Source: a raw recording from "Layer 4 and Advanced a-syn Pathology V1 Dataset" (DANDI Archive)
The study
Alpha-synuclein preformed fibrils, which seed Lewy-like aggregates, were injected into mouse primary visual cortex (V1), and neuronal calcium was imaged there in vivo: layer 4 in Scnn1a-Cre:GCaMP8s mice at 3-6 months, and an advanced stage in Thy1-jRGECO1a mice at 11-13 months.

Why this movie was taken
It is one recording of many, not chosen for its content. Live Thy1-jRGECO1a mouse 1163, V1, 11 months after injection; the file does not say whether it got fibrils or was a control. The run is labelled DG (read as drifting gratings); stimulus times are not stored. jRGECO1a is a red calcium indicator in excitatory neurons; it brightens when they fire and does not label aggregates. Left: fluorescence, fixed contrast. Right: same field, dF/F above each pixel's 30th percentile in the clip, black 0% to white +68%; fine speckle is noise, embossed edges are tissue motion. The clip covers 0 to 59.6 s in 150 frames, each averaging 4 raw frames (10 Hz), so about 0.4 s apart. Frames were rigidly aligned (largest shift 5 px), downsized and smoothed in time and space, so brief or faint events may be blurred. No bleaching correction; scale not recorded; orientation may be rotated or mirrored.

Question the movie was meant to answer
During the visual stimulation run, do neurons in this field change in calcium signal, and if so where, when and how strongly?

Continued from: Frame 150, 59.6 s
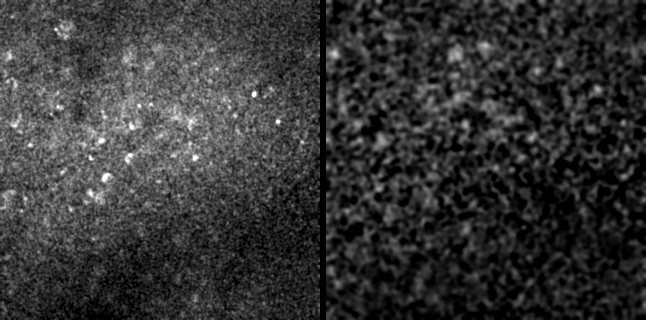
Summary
Excitatory V1 neurons receive thalamic and local synaptic input. Their spikes admit calcium, jRGECO1a brightens as it binds it, and pumps and buffers then clear it. Over the minute, most of this population stayed near baseline while small, changing sets of cells fired in staggered bursts. Single cells took turns at 0.8–5.2 s, and several climbed together by 6.8 s before diverging. A left-edge cell peaked at 11.6–12.0 s, and the bottom-edge cell stayed active until about 16 s. Scattered cells rose within one step at 27.6 s. A neuron right of centre, also active at 7.6 s, was strongest at 31.2–31.6 s, apparently with calcium in a dendrite. Later, one soma left of centre stayed active until about 42 s, an upper-left cell fired repeatedly (about 3, 26, 35, 42.5 and 50.5 s), and an upper-left-edge cell stayed raised for over five seconds until about 59 s. Beneath these bursts the neuropil rose and fell together across the field on a cycle of about 4 s, highest at 27.6 and 31.6 s (13–15% above its usual level) and about 10% below it at 16.8–17.2, 36.8 and 44.8 s. Only from about 28 to 33.5 s did the focal plane clearly shift.

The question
Largely yes. Individual somata across the upper, left, central and bottom-edge regions rise for about one to several seconds, and the strongest reach the top of the +68% display range, so their true peaks may be higher. Clear cases in steady focus are the left-edge cell at 11.6 s, the cell left of centre at 40.4–41.6 s, the upper-left cell at 50.0–51.2 s and the upper-left-edge cell at 53–59 s. The top-centre cell at 33.2 s is less secure because the plane was displaced. The whole neuropil also changes, with peaks near 4, 7.6, 11.6, 15.6, 19.6, 24, 27.6, 31.6, 35.6, 39.6, 43.6, 47.6 and 56 s. The same four-second rhythm appears in the other grating runs examined and is not significant in a spontaneous run of this mouse a month later, so repeated gratings probably drive it. Individual bursts did not gather at one point of the cycle, so which cells the gratings drove, and their tuning, cannot be told without stimulus times. Without treatment or a matched comparison the movie says nothing about synuclein.

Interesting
1. Neighbouring neurons often fired at different times, as in the left-of-centre pair (the upper at 1.6, 4.8 and 6.8 s, the lower at 12.0 and 16.0 s) and the lower-left somata (56.8–58.4 s). This fits the mixed orientation preferences described for mouse V1 (PMC5519560), or different inputs. I am fairly confident of the timing, less so of the cause. Motion-corrected traces aligned to grating direction over repeated trials would test it.

2. The four-second rhythm is coherent across the field, like the neuropil responses to gratings reported in mouse V1, which are more reliable than those of single somata (PMC5519560). Tissue brightness changed by a similar fraction everywhere while the excess brightness of puncta did not follow it, which argues against stray screen light, laser drift or focus. The deep dips about 1.2 s after some peaks may be suppression after a stimulus, or arousal; that is a guess. Stimulus timestamps, with running and pupil records, would decide.

3. Intense puncta stayed steady while adjacent somata brightened (42–44 and 50.8 s). They are probably lysosomal indicator, known for jRGECO1a (PMC4846379) and in Thy1-jRGECO1a mice (PMC6181368), or lipofuscin, with moderate confidence; nothing here links them to aggregates. Spectral imaging of unlabelled littermates, then LAMP1 and phospho-synuclein staining of the same tissue, would distinguish these.

